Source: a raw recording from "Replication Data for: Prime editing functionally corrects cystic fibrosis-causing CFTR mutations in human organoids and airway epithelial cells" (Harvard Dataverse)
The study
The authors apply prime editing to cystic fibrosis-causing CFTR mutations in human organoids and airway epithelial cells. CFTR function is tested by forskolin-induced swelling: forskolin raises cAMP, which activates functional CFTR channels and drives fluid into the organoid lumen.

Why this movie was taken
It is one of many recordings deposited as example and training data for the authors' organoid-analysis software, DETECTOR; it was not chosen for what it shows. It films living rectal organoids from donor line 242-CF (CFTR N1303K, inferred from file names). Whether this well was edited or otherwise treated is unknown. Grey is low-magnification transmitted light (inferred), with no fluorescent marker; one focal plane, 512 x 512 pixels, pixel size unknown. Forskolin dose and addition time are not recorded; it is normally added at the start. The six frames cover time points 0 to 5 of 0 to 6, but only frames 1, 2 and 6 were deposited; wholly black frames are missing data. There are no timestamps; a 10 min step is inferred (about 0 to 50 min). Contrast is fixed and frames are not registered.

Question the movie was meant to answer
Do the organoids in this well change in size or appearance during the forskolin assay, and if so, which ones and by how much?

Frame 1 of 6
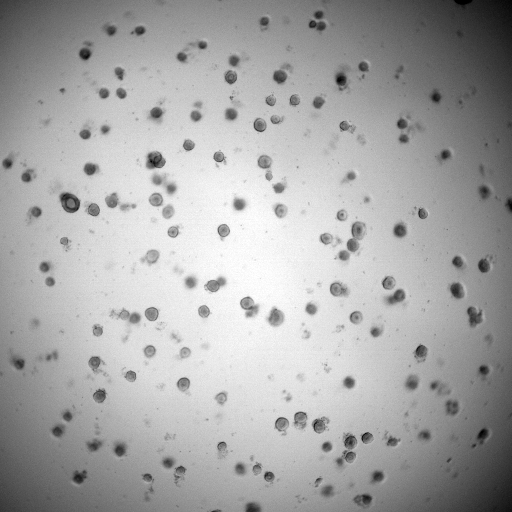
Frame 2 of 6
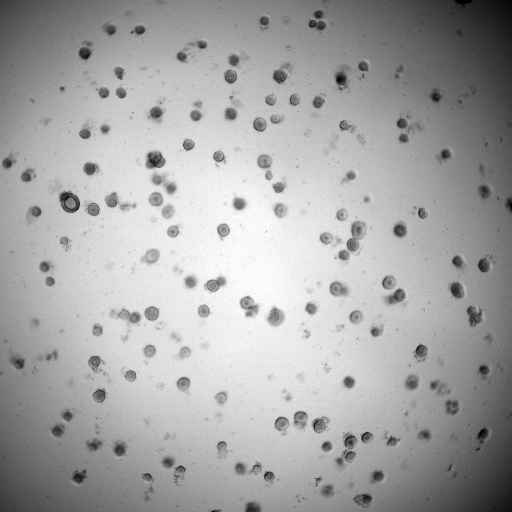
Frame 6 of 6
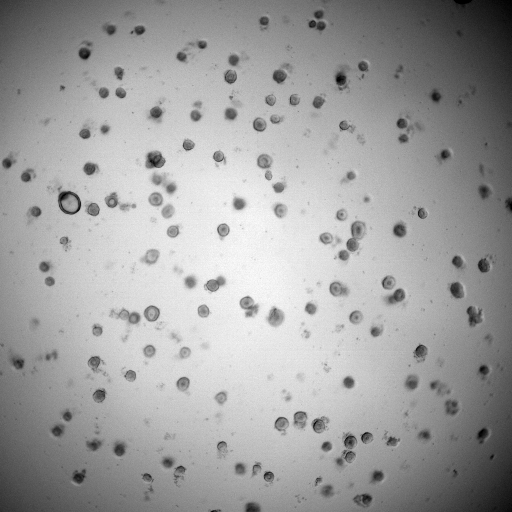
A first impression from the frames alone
Sparse strong swellers among mostly unchanging organoids from one donor. Frames: two organoids swell clearly (earlier estimates about 40% and 30% in projected area), while the median of 88 traceable organoids changes by about 1%. One compact organoid beside the large responder stays compact, so close neighbours under nearly the same conditions differ. Knowledge: N1303K impairs CFTR folding and gating, and rare swellers among non-responders have been seen after prime editing of F508del. Inference: the strong swellers may be corrected clones, but maturity, residual activity of the second allele or another chloride channel would look the same. Treatment is unknown.

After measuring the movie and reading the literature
Few organoids swell while most stay unchanged
In one field of cystic fibrosis gut organoids, 2 of 104 traced organoids clearly swelled over roughly 50 minutes and two small neighbours opened a brighter cavity without clear growth, while the rest hardly changed; why is not known.

What would settle the cause is missing: the genotype of the responders, the treatment of the well, and controls without forskolin, with a CFTR inhibitor or without editing. None can be run here, so the interpretation stays open.

The observation holds. Forskolin opens working CFTR channels, and an organoid with enough of them fills with fluid. In this well 2 of 104 traced organoids swelled strongly, by 42% and 27%, while the median changed by about 1% with a robust spread of 5%. A second method gave 45% and 28%, though it was unreliable on small or blurred objects. Drift was below half a pixel, and a compact neighbour of the larger responder stayed the same. The images are single focal planes, so projection did not make this; only three of six time points exist, so its course is not known.

The split is not wholly clean. Scoring lumen opening in all 147 organoids detected in frame 1 found the two swellers far above the rest, one further small organoid above noise, and a second at the noise limit. Both lie near a strong sweller, which looked like clustering. That idea did not survive: lumen-openers in the other well are not clustered, and in this well the pattern fades when more organoids are included.

The other well, from the same donor, had no strong sweller, but 6 of 139 organoids opened their lumen weakly and none showed the reverse beyond the same limit. Its recording is shorter and its treatment unknown, so it is no control. It does speak against a simple division into responders and inert organoids.

Why do a few swell? In a prime-editing study, correction of a few cells is the simplest guess. In prime-edited F508del organoids a single swelling organoid was picked and proved repaired, and unrepaired clones did not respond (PMC8356249); N1303K with a class I allele did not swell with forskolin alone (PMC10931982). But N1303K with a milder second allele swells, single organoids vary under modulators (PMC10937908), and weak graded openings in both wells fit uneven residual function. I put correction at 45%, uneven function at 40%, CFTR-independent filling at 12% and artefact at 3%.

The source paper could not be opened; only its title and the record were read. Sparse swellers are an expected readout of this kind of experiment and are already published for other CFTR mutations. What is left is one N1303K (inferred) example with unknown cause: real, ordinary and low in interest.

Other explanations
1) Uneven residual or drug-assisted CFTR function in unedited organoids, through maturity, lumen geometry or second allele (about 40%). For: graded lumen opening in both wells; N1303K/G461E swells about 25% (PMC10931982); single-organoid responses vary under modulators (PMC10937908). Against: 102 of 104 do not swell strongly; B was neither very large nor open at frame 1; initial area does not predict change (Spearman -0.15, p 0.12).
2) CFTR-independent or spontaneous lumen filling (about 12%). For: no control without forskolin or with inhibitor; weak openings in both wells. Against: PMC8356249 states that filling in these organoids depends fully on CFTR.
3) Focus, drift, threshold or illumination artefact for A and B (about 3%). Against: drift below 0.4 px, walls move outward, neighbours do not change, two area measures agree, and there is no left-right trend in lumen signal without the top four (Spearman -0.07, p 0.42). For the two weak openings a focus change or rotation in one focal plane remains possible.
Projection or averaging: one focal plane with no projection, so A and B are not made by it; out-of-plane movement is not measured. Only 3 of 6 time points survive, so the time course between frames 2 and 6 is unknown, and one field cannot give a rate for the well.

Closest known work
Nearest, PMC8356249 (passages read): in prime-edited CFTR-F508del intestinal organoids a single organoid swelled after forskolin, was picked and sequenced as heterozygously repaired; responders were counted as editing efficiency, never more than four for prime editing; unrepaired clones did not respond. Same: sparse swellers among non-responders from one CF donor. Differs: F508del and R785*, known treatment, genotype checked. Left as new: only an N1303K (inferred) example, and weak lumen opening without clear growth; cause unknown.
PMC10931982 (passages read): N1303K/class I does not swell with forskolin alone; N1303K/G461E swells about 25%. Unedited, averaged.
PMC10937908 (passages read): heterogeneous single-organoid swelling under modulators, partly from small or nonviable structures. F508del.
PMC13763470 (first part read): swelling rises with the wild-type fraction in mixed lung organoids over 24 h.
Search results only, not opened: PMC10531629, PMC5622110, PMC7584657.

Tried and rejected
Patchy response: not repeated in s5. A 0.91-0.92 threshold failed on main. Edge-gradient radii gave false large changes on small or blurred objects, so they only cross-check A and B. Unregistered s5 difference image was dominated by drift and redone with registration. Peaks at x473,y445, x448,y460, x251,y458, x62,y91, x40,y102 and x24,y164 were rejected as moving specks (paired bright/dark spots, most already present in frame 2 minus 1). x65,y243, x285,y20 and x270,y100 were rejected as swellers. The profile centred on x129,y316 was misplaced and is not used. z values are not compared between wells, because the noise differs (SD 0.019 and 0.009).

